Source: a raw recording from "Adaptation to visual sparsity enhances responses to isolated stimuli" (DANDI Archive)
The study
The authors image genetically targeted motion-vision neurons in the optic lobe of living, head-fixed fruit flies viewing light and dark patterns, and ask whether and how these neurons adapt to stimulus sparsity, that is, whether contrast changes are rare and isolated or dense. The optic lobe is built of repeating columns; neighbouring columns serve neighbouring points of the visual field.

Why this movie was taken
It is one of many recordings across cell types, not chosen for what it shows. It shows Mi1 neurons (ON-pathway medulla cells) expressing GCaMP6f (genotype field: +;UASGC6f;R19F01; brighter = more calcium) in a female, 2-7 days old, in one optical plane. Top: fluorescence, background subtracted. Bottom: change from each pixel's clip median (grey none, white brighter, black dimmer). First minute of a 15 min recording: 195 frames, each averaging 4 raw frames, about 0.31 s apart at the stated 13 frames/s (the file also carries a conflicting rate of 3). Stimulus identity and times are not recorded; no scale. Large alignment jumps were undone in 8 raw frames; remaining whole-image jumps are not neural activity. Speckle is photon noise, paired black and white edges may be tissue motion, and faint stripes may be stray stimulus light. Orientation may be rotated or mirrored.

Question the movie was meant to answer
Does calcium in Mi1 neurons change during visual stimulation, and if so when, where and in which direction?

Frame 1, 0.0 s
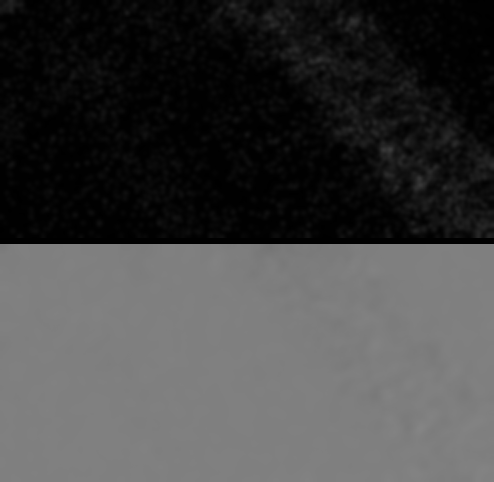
Mi1 neurons form a retinotopic sheet in the medulla, with one cell per column, so the calcium in each arbor reports on roughly one point of the fly's view. From other work, light hyperpolarizes photoreceptor-driven L1 cells. L1 then releases less glutamate, which relieves inhibition of Mi1 through glutamate-gated chloride channels (GluClα), with GABA-gated Rdl channels also contributing (PMC6845231). Mi1 depolarizes and passes this ON signal through probably cholinergic synapses to T4 dendrites in layer M10 (PMC5435463), where direction selectivity arises. Mi1 arbors spread mainly in layers M1, M5 and M9-10, so a single optical plane cuts through many columns at one or more of these layers. The experiment asks whether brightening raises Mi1 calcium, and whether the response depends on how sparse the contrast changes are.

At the start, the Mi1 arbors carry low calcium, close to their typical level for this minute: GCaMP6f is dim throughout, and the change map is almost uniformly grey. The labelled neurites form an oblique band, probably one or two arbor layers, with a few brighter clumps along one margin that may be individual columnar terminals. These clumps could reflect denser neurites or more indicator as easily as higher calcium. No column stands out as responding, and without stimulus timing this cannot be called a dark or unstimulated state.

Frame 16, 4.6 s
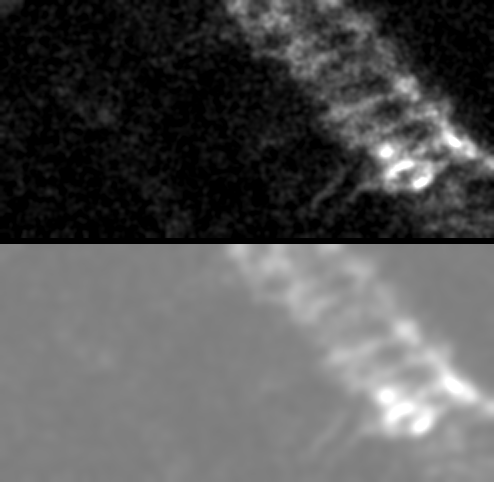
Mi1 calcium stays low through 4.0 s, then rises steeply within about half a second, starting at one end of the sheet. At 4.3 s a terminal cluster there is already at about 40% of its 4.6 s level and the neuropil just beyond it has completed its rise, while the opposite end has gained far less; by 4.6 s every visible column is bright. Such a fast, widespread increase fits an ON depolarization opening voltage-gated calcium channels after brightening over much of the fly's view, perhaps reaching one side of it slightly sooner, though no stimulus record confirms that.

The active arbors now resolve into two margins joined by cross-strands, probably two arbor layers or sublayers linked by columnar axons, which favours the two-layer reading of the band. Calcium rises most in the terminal cluster, including clumps faintly visible at the start, while the labelled neuropil just beyond brightens much less. The two are about equally bright at rest, so less indicator is not an obvious explanation; those columns may view a part of the scene that changed less. The tissue jogs slightly about every 1.2 s during the quiet without brightening the arbors, and the clump positions match, so movement is not the cause, although it may alter which fine processes beside the band are visible.

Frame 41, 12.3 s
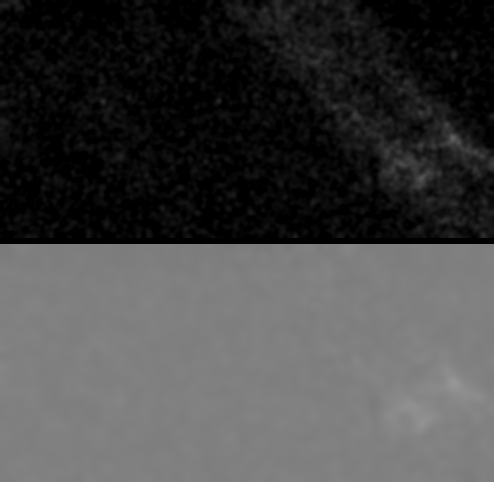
Mi1 calcium does not stay elevated. The first response finishes unevenly: the end opposite the cluster peaks last, at about 4.9-5.2 s, when the neuropil beyond the cluster is already emptying. Calcium then falls and rises repeatedly across nearly all the visible columns, with peaks near 6.8, 8.8 and 11.1 s and lows near 5.8, 8.0, 10.2 and 12.3 s, a beat of about 2.1 s. In these later cycles both arbor margins and their cross-strands rise within about 0.1 s of each other, so these are shared swings rather than activity passing from column to column. Repeated brightening and darkening of a wide part of the view would do this, probably with Mi1 depolarizing to light and repolarizing as calcium is pumped out, but no stimulus record confirms it.

The same terminal cluster is strongest each time, which suggests a lasting difference in neurite density, indicator or input. Its later peaks stay within about 15% of the first, so no adaptation is obvious. Fine processes beside the band reappear at 8.6 and 11.1 s, weakening the idea of a one-off depth shift. They are missing at 7.1 s, when the arbors look smoother, so recurring tissue movement may still contribute.

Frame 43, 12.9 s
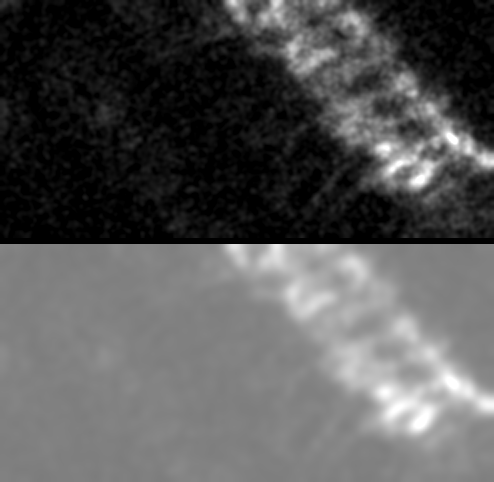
Mi1 calcium climbs again from near baseline, and this time the rise is graded: the arbors are at an intermediate level at 12.6 s and strongly bright by 12.9 s. Both arbor margins and the cross-strands brighten at both steps, with no sign of activity travelling from column to column, so a shared input, probably another widespread brightening, remains the best explanation. Mi1 depolarization is known to be much faster than this, so the 0.6 s climb probably reflects calcium build-up, GCaMP6f kinetics and frame averaging, or a gradual stimulus.

The usual terminal cluster and the neighbouring stretch of the opposite margin are already slightly raised at 12.3 s. That could be calcium left from the previous response or an early start to this one. The fine processes beside the band brighten too while the terminals stay in place. They are therefore probably Mi1 neurites sharing the calcium rise, although small focus shifts may still affect how clearly they show. The response shows no obvious weakening so far.

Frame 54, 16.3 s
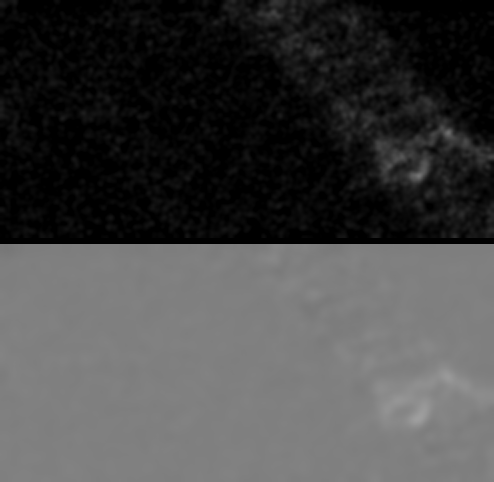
Mi1 calcium completes another shared cycle. It falls from the 12.9 s peak through an intermediate level at 13.5 s to near baseline at 14.2 s, climbs to a matching peak at 15.1 s, then falls again by 16.3 s. Lows at 12.3, 14.2 and 16.3 s keep the beat of about 2 s, which favours a repeating wide-field light-dark stimulus. A second fly's Mi1 recording, also from the start of its session, peaks within one sampled frame of these times, so a spontaneous rhythm is very unlikely. Each fall takes about 1.2-1.3 s, probably as Mi1 repolarizes, its calcium channels close and calcium is cleared, with GCaMP6f unbinding adding delay. The equal peaks show no obvious adaptation.

The strongest terminal cluster and the opposite margin again keep slightly raised calcium at 14.2 and 16.3 s. This favours incomplete clearance after their larger responses over an early start to the next one.

At 14.8 s the arbors are bright, yet their cross-strands blur and the fine processes are missing. Tissue movement or a depth shift therefore probably alters detail within these shared swings, without producing them.

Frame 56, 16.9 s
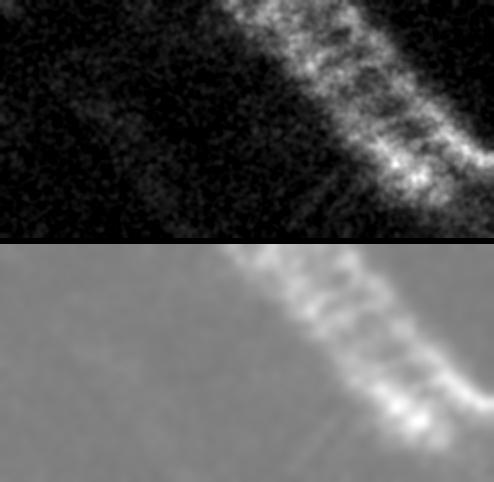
Mi1 calcium climbs into another shared response, rising from near baseline at 16.3 s through an intermediate level at 16.6 s to strong GCaMP6f fluorescence by 16.9 s. Coming about 1.8 s after the 15.1 s peak, at similar strength, it supports the roughly 2 s beat and still gives no sign of obvious adaptation.

The strongest terminal cluster and nearby opposite margin look further advanced at 16.6 s than the farther columns. Relative to each column's own response, though, the lead is only about 0.1 s or less. Calcium left from the previous cycle could give the cluster this head start, and the order in which the plane is scanned could add to it, so earlier input there is not established. The cluster changes from loops to compact clumps, so tissue movement may also affect this comparison.

A faint, parallel band across the dark neuropil also brightens slightly. It is probably another Mi1 arbor layer, mostly out of plane, and the fine processes running toward it may be columnar axons. It lies about three times as far from the bright band as that band's margins lie from each other, so the margins could be parts of a thick M9-10 terminal with M5 beyond, but this is a guess.

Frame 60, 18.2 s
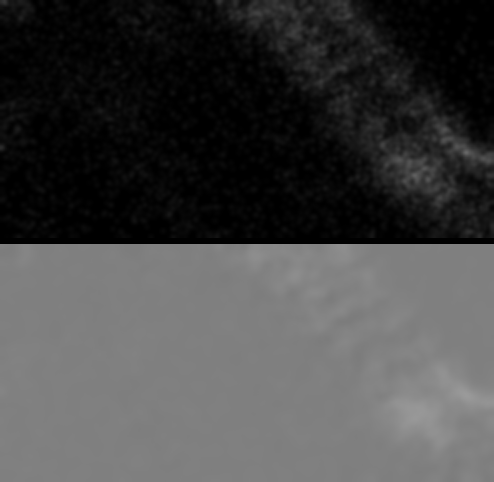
Mi1 calcium holds near its peak until 17.2 s, then falls in every visible column, through an intermediate level at 17.5 s to about a tenth to a sixth of its peak rise by 18.2 s. If the scene darkened, L1 would release more glutamate and Mi1's chloride channels would open again. Mi1 would then repolarize while calcium is cleared and unbinds from GCaMP6f. Calcium is still falling at 18.2 s, so this is not yet a turning point and cannot confirm that the beat continues.

The strongest terminal cluster and adjoining opposite margin stay brightest at 17.5 s and remain the most raised at 18.2 s. Scaled to their own peaks, however, the cluster and the far end empty at nearly the same rate, both keeping about two thirds at 17.5 s and about 15% at 18.2 s. The cluster therefore carries a larger signal that clears at the ordinary pace, from more calcium, more indicator or denser neurites; longer drive is not needed.

The cluster's clumps become loops at 17.5 and 17.8 s, then a blur, so shifting focus probably still affects such regional comparisons.

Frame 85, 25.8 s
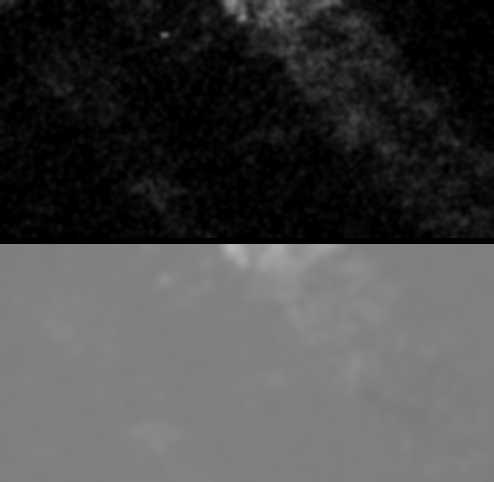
Mi1 calcium drops out of its 2 s beat after a seventh response and stays low for several seconds, then returns in a different set of columns. From 19.4 to 24.6 s both arbor margins sit at or slightly below their typical level throughout. At 19.4 s the old rhythm should have left them clearly bright, so the shared drive has probably stopped or weakened. A second fly's Mi1 cells, imaged from the same point in the session, show the same seven responses and fall silent at the same time, which strongly supports stimulus driving over a spontaneous rhythm.

By 25.5-25.8 s, arbors at the opposite end of the sheet brighten, while the formerly strongest cluster stays near baseline. Because Mi1 is retinotopic, the likeliest reading is brightening in only part of the fly's view so far, either a local change or the leading part of something moving. That cluster's earlier dominance therefore need not mean it always responds most. Patches of the faint parallel band brighten too, perhaps as other layers of active columns. The tissue looks soft at 25.8 s, so a shift in focus could account for some of this pattern; a tiny bright dot present only then is not evidence of a responding cell.

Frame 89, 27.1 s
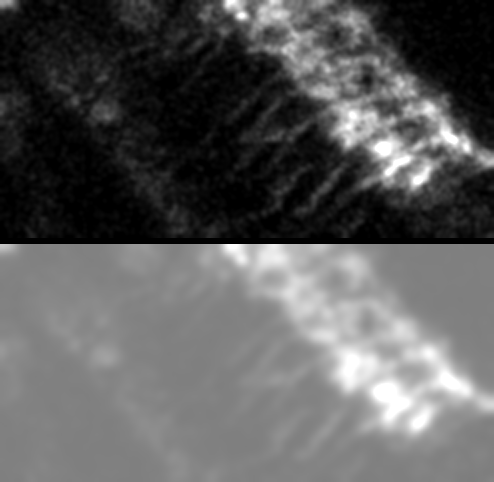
Mi1 calcium spreads along the retinotopic sheet over about a second instead of rising everywhere at once. The end active at 25.8 s brightens further at 26.2 s, joined by a mid-sheet terminal, while the usual strongest cluster stays near baseline. That cluster is clearly raised at 26.5 s and brightest by 26.8-27.1 s.

The likeliest cause is a bright edge sweeping across the view, relieving Mi1 of L1's inhibition column by column. Calcium remains high in the first columns, which fits light left behind an edge better than a narrow passing bar, though slow GCaMP6f decay could add to it. The 25.8 s response was therefore probably the leading part of a moving one rather than a local brightening.

Tissue blurs at 26.5 s, but the mid-sheet terminal holds its position between 26.2 and 27.1 s, so movement alone is unlikely to create this order. The columnar processes and faint parallel band brighten too, as expected if whole Mi1 cells are active. Neuropil beyond the cluster is only beginning to rise by 27.1 s.

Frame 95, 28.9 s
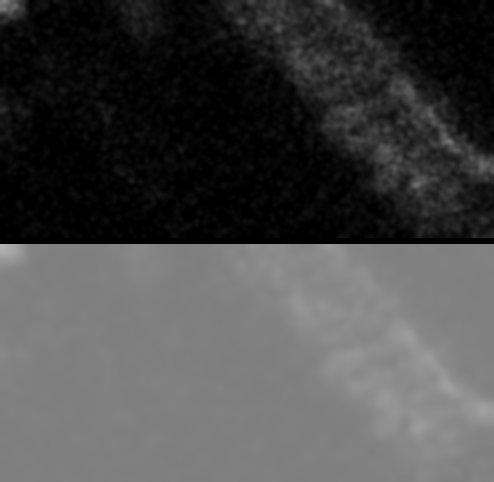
Mi1 calcium stays high until about 27.7 s, then drains from the whole visible sheet, falling step by step from 28.0 s to about an eighth to a quarter of its peak by 28.9 s. Before it falls, the leading end climbs by roughly another quarter at 27.4-27.7 s, while the arbors beyond the usual strongest cluster fill and peak at 27.7 s. The sweep therefore reaches those arbors last, although focus still shifts.

Unlike the staggered rise, the fall shows no clear order from column to column. That weighs against a narrow bar passing across the view and fits light left behind an edge and then removed everywhere. A fading response to steady light is also possible: in other work, Mi1 calcium after a light step decays to a plateau within 2 s (PMC6845231). The late climb at the leading end hints at renewed drive there, but it coincides partly with tissue blur. The decline resembles earlier ones, as expected if calcium clearance and GCaMP6f unbinding set its pace.

The columnar processes and faint parallel band are weak by 28.0 s, before the main arbors empty, perhaps because their smaller signals reach the detection limit sooner.

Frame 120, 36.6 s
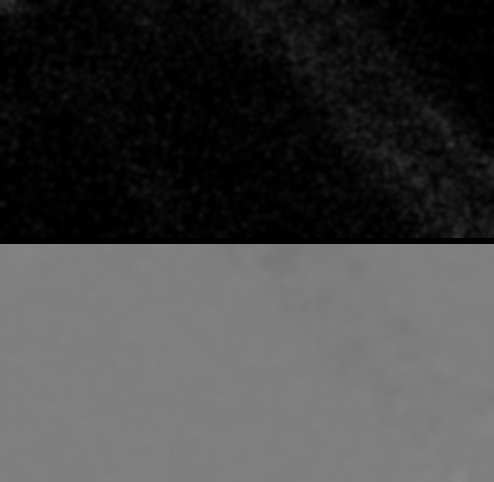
Mi1 neurons finish emptying of calcium and then stay quiet: from 30.5 to 36.6 s GCaMP6f stays low and flat in both arbor margins. The arbors still dim clearly between 28.9 and 30.2 s, the slow tail of the decline as the last calcium is cleared and leaves the indicator.

The margins remain faintly visible, so loss of the tissue from the plane does not explain the low. The quiet is unbroken for many periods of the former 2 s beat, so that rhythm is not continuing. Mi1's drive has probably stopped, either because the scene is dark and L1's glutamate keeps its chloride channels open, or because the scene is unchanging and its response has faded. Fluorescence slightly below the median need not mean extra inhibition, since that reference includes active periods.

A patch at the edge of the imaged area far from the main band keeps flickering every second or so while the arbors are flat, so its brightness there tracks tissue moving in and out of view rather than Mi1 calcium.

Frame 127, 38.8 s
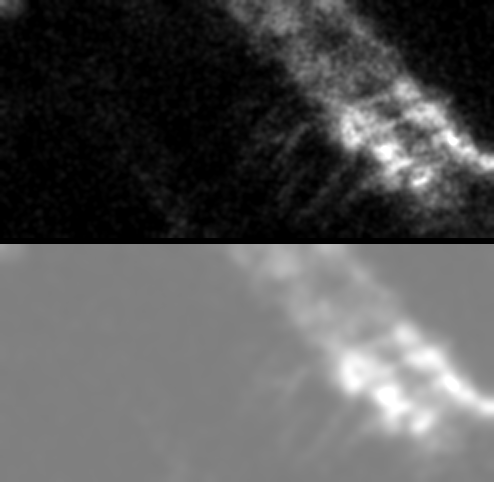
Mi1 calcium rises again after the long quiet, once more as a wave along the retinotopic sheet. The end that led at 25.8 s is barely raised at 37.5 s, but by 38.2 s its columns are strongly active through mid-sheet while the usual strongest cluster stays dim. The cluster joins at 38.5 s and dominates at 38.8 s, with the arbors beyond it partly risen.

Unlike the earlier sweep, the first columns are already fading at 38.8 s. This suggests that Mi1 cells repolarize behind the front, as a passing bright bar would cause, although a transient response to a moving edge would look similar. Those arbors also lose detail, so shifting focus may exaggerate the fall.

The matching direction, about 12 s later, favours a repeated moving stimulus over spontaneous activity. Columnar processes beside the cluster strengthen as it peaks, supporting their identity as Mi1 neurites. The patch at the far edge of the imaged area also brightens, but it flickers with tissue movement, so this adds little.

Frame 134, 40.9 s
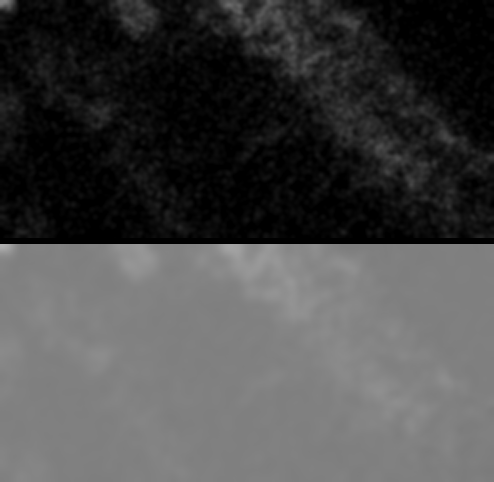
Mi1 calcium finishes its sweep, rises again in the columns that led, and then drains from the whole sheet. The strongest cluster stays high through 39.4 s as the arbors beyond it fill, so the wave reaches those last columns. The leading end is still dim at 39.1 s, although its cross-strands are sharp again, so focus alone does not explain its earlier fade. It then brightens at 39.4 s and is strongest by 40.0 s, as the cluster declines.

This second rise runs back along the sheet: columns beside mid-sheet peak at about 39.4 s, the next ones at 39.7 s and the leading end at 40.0 s. A single bar passing in one direction cannot easily explain it. Reversed motion, or a second bright feature entering from the other direction, fits better, and an ordered progression is hard to produce by a depth shift.

The parallel band and distant rounded patches are also prominent by 40.0-40.3 s, perhaps other layers or columns past the leading end reached by the second rise. From 40.0 to 40.9 s the main arbors fall to about a quarter of peak or less, probably as Mi1 repolarizes and calcium is cleared. The leading end stays most raised, fitting its later activation. Blur at 40.6 s limits finer comparison.

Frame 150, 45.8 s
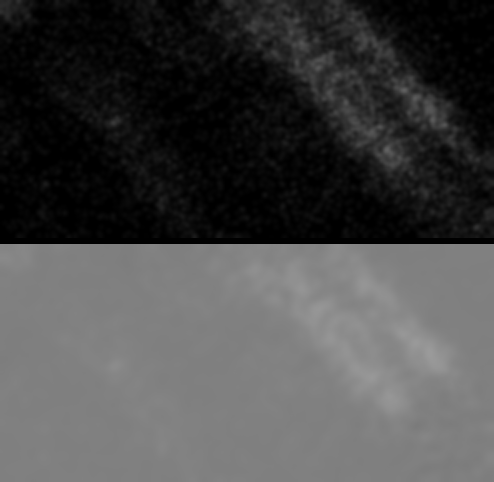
Mi1 neurons empty of calcium, rest for about 3 s, then respond again over only part of the retinotopic sheet. The arbors dim clearly between 40.9 and 41.8 s. GCaMP6f then stays at or slightly below its typical level through 44.9 s, probably because the scene is dark or unchanging.

By 45.8 s the mid-sheet columns are strongest, the leading end is moderately raised, and the arbors beyond the active stretch stay dim. Both margins stop responding at roughly facing positions, as expected if the same Mi1 cells supply both layers. This pattern fits a bright edge or bar caught partway across the view, or a local brightening; one active time point cannot show direction, and shifting focus could affect the boundary.

A distant rounded patch remains slightly raised at 41.8 s, after the main arbors have emptied, perhaps clearing calcium more slowly. It is dim at 45.8 s, so its columns may not have been driven yet, or it may be out of focus.

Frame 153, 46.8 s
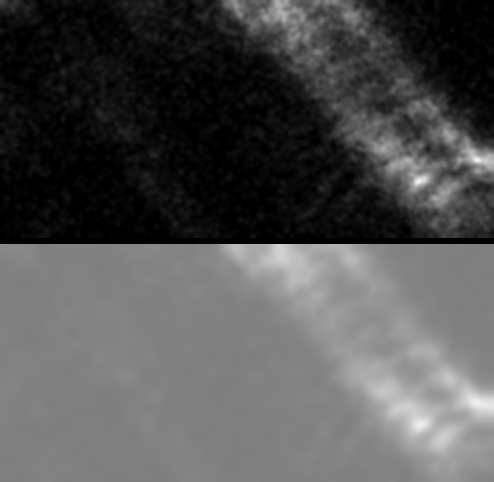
Mi1 calcium rises over the rest of the sheet within a third of a second, so the partial response at 45.8 s was probably a front caught partway rather than a local brightening. By 46.2 s the leading end, mid-sheet and usual strongest cluster are all strongly active. The arbors beyond the cluster barely respond until 46.5 s, when their loops appear, and they peak at 46.8 s. The order matches the two earlier sweeps, but the front crosses from the leading end to the cluster in only about 0.1-0.2 s, against roughly half a second before. A faster edge or bar, or brightening of most of the view with only the last columns delayed, would fit. It starts about 8 s after the last one, against 12 s before, so the sweeps are not evenly spaced.

Mid-sheet columns near the leading end dim slightly by 46.5 s while the tissue is still sharp, then more by 46.8 s, as if Mi1 is repolarizing behind the front. The cluster shifts and blurs at 46.8 s, so movement may exaggerate the fall.

Columnar processes and the parallel band brighten at 46.2 s, and the distant rounded patch by 46.5 s. All are weaker by 46.8 s.

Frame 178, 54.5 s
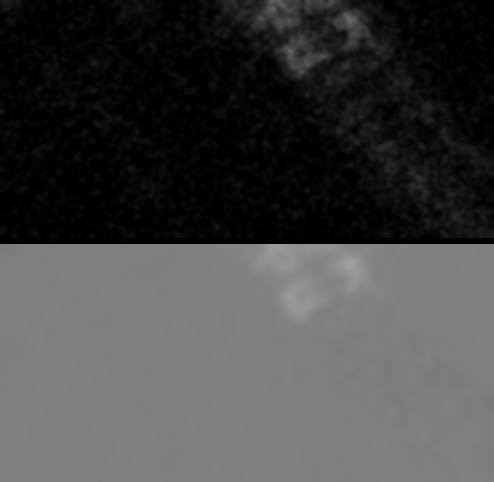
Mi1 neurons clear the calcium left by the sweep in two unequal steps, rest for several seconds, then respond again in just the columns that led before. The usual strongest cluster pauses in its fall at 47.1-47.7 s. The leading end, nearly empty by 47.7 s, then rises weakly a second time: a few of its columns show sharp loops at 48.3 s, at under half their earlier peak, before fading by 49.2 s. The mid-sheet stays low, so this is renewed local drive rather than slow clearance, perhaps a weak second feature or reversed motion. Tissue blurs at 48.0 s, but the loops stand out in sharp views before and after it, so movement alone does not create them.

Calcium is flat from 49.8 to 54.2 s, so Mi1's drive has probably stopped.

By 54.5 s the leading columns are moderately active, and activity ends at facing points on both margins, along a cross-strand. This supports the same columnar cells supplying both layers. It is probably the start of a fourth sweep, about 9 s after the third, but a local brightening would look the same so far.

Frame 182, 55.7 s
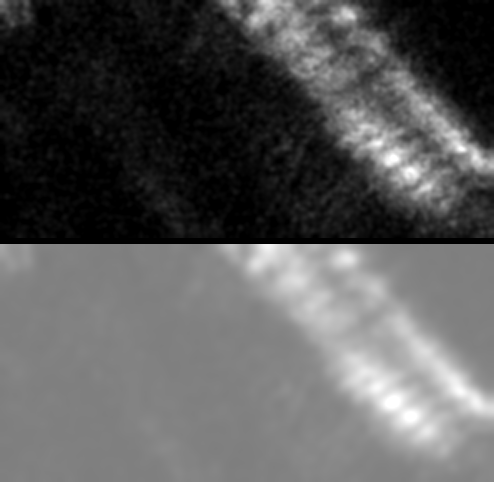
Mi1 calcium rises column after column along the retinotopic sheet, so the response at 54.5 s was the start of a fourth sweep rather than a local brightening. The leading columns strengthen at 54.8 s, mid-sheet is strongly active by 55.1 s, the usual strongest cluster begins to fill at 55.4 s, and it dominates at 55.7 s. The first arbors beyond it have risen by then too, while the farthest stay weak. The front takes about 0.8 s from the leading end to the cluster.

Both margins and their cross-strands are recruited nearly together as the front advances, which further supports columnar Mi1 cells spanning both layers. A bright edge or bar moving across the view, relieving each column's L1 inhibition in turn, remains the likeliest drive.

The first columns dim only modestly, if at all, by 55.7 s, when the arbors also look smoother from shifting focus. Lasting light behind an edge would explain this, but slow calcium clearance and GCaMP6f decay could hide a passing bar. The parallel band brightens faintly, probably as other Mi1 arbors join; the patch at the far edge of the imaged area brightens with the tissue shift, so it is poor evidence.

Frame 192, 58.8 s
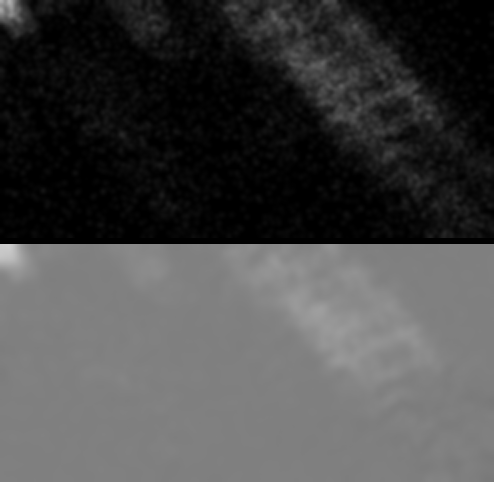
Mi1 calcium shuts off behind the front, rises a second time in the columns that led, and then drains from most of the sheet. By 56.3 s the leading end has lost about two thirds of its response while the usual strongest cluster stays high and its columnar processes are sharp. This favours a passing bar or transient Mi1 response over the sustained light behind an edge considered at 55.7 s.

The leading end recovers by 57.2 s, while the cluster's clumps hold their places, so a focus shift is unlikely to explain it. A dimmer stretch separates the two, then fills by 57.8 s as the cluster fades. This second rise runs forward, starting at about 57.1 s at the leading end and about 0.3 s later in mid-sheet, the reverse of the order near 40 s. A second bright feature entering from the same side fits here, but it only slows the cluster's decline instead of driving it again.

The tissue shifts around 57.8 s, making that boundary less certain. By 58.8 s the main arbors retain about a quarter of their peak or less. The patch at the far edge of the imaged area stays bright, probably because it has moved into view; a rounded patch nearer the leading end also dims slowly, which could mean slower clearance.

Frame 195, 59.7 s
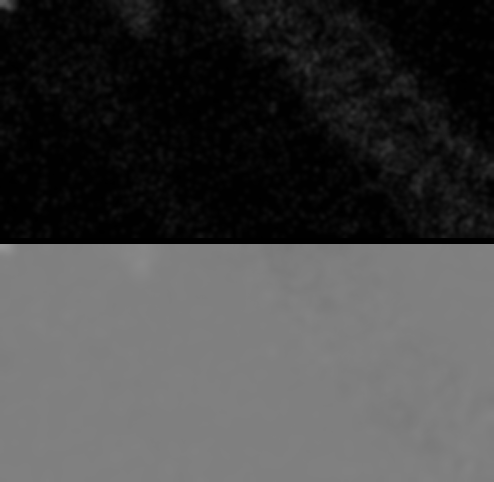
Mi1 neurons clear almost all the calcium left by the second rise, so the sheet ends the minute close to rest. The arbors that were still raised at 58.8 s lose much of that excess by 59.1 s, are nearly at their typical level by 59.4 s, and reach it or go slightly below by 59.7 s, when the leading and mid-sheet columns still sit a little above their quiet level. The fall slows as it nears baseline, as expected when Mi1 has repolarized and only calcium clearance and GCaMP6f unbinding remain. Both margins stay faintly visible, so the arbors have not left the plane, and no new front appears.

The patch at the far edge of the imaged area dims steeply, but it slips out of view and follows tissue movement, so it says little about calcium. The rounded patch nearer the leading end stays slightly raised, perhaps clearing more slowly.

Over this minute, Mi1 responds by raising calcium, first in seven shared responses about 2 s apart and later in sweeps along the sheet. Without stimulus times, adaptation to sparsity cannot be judged.

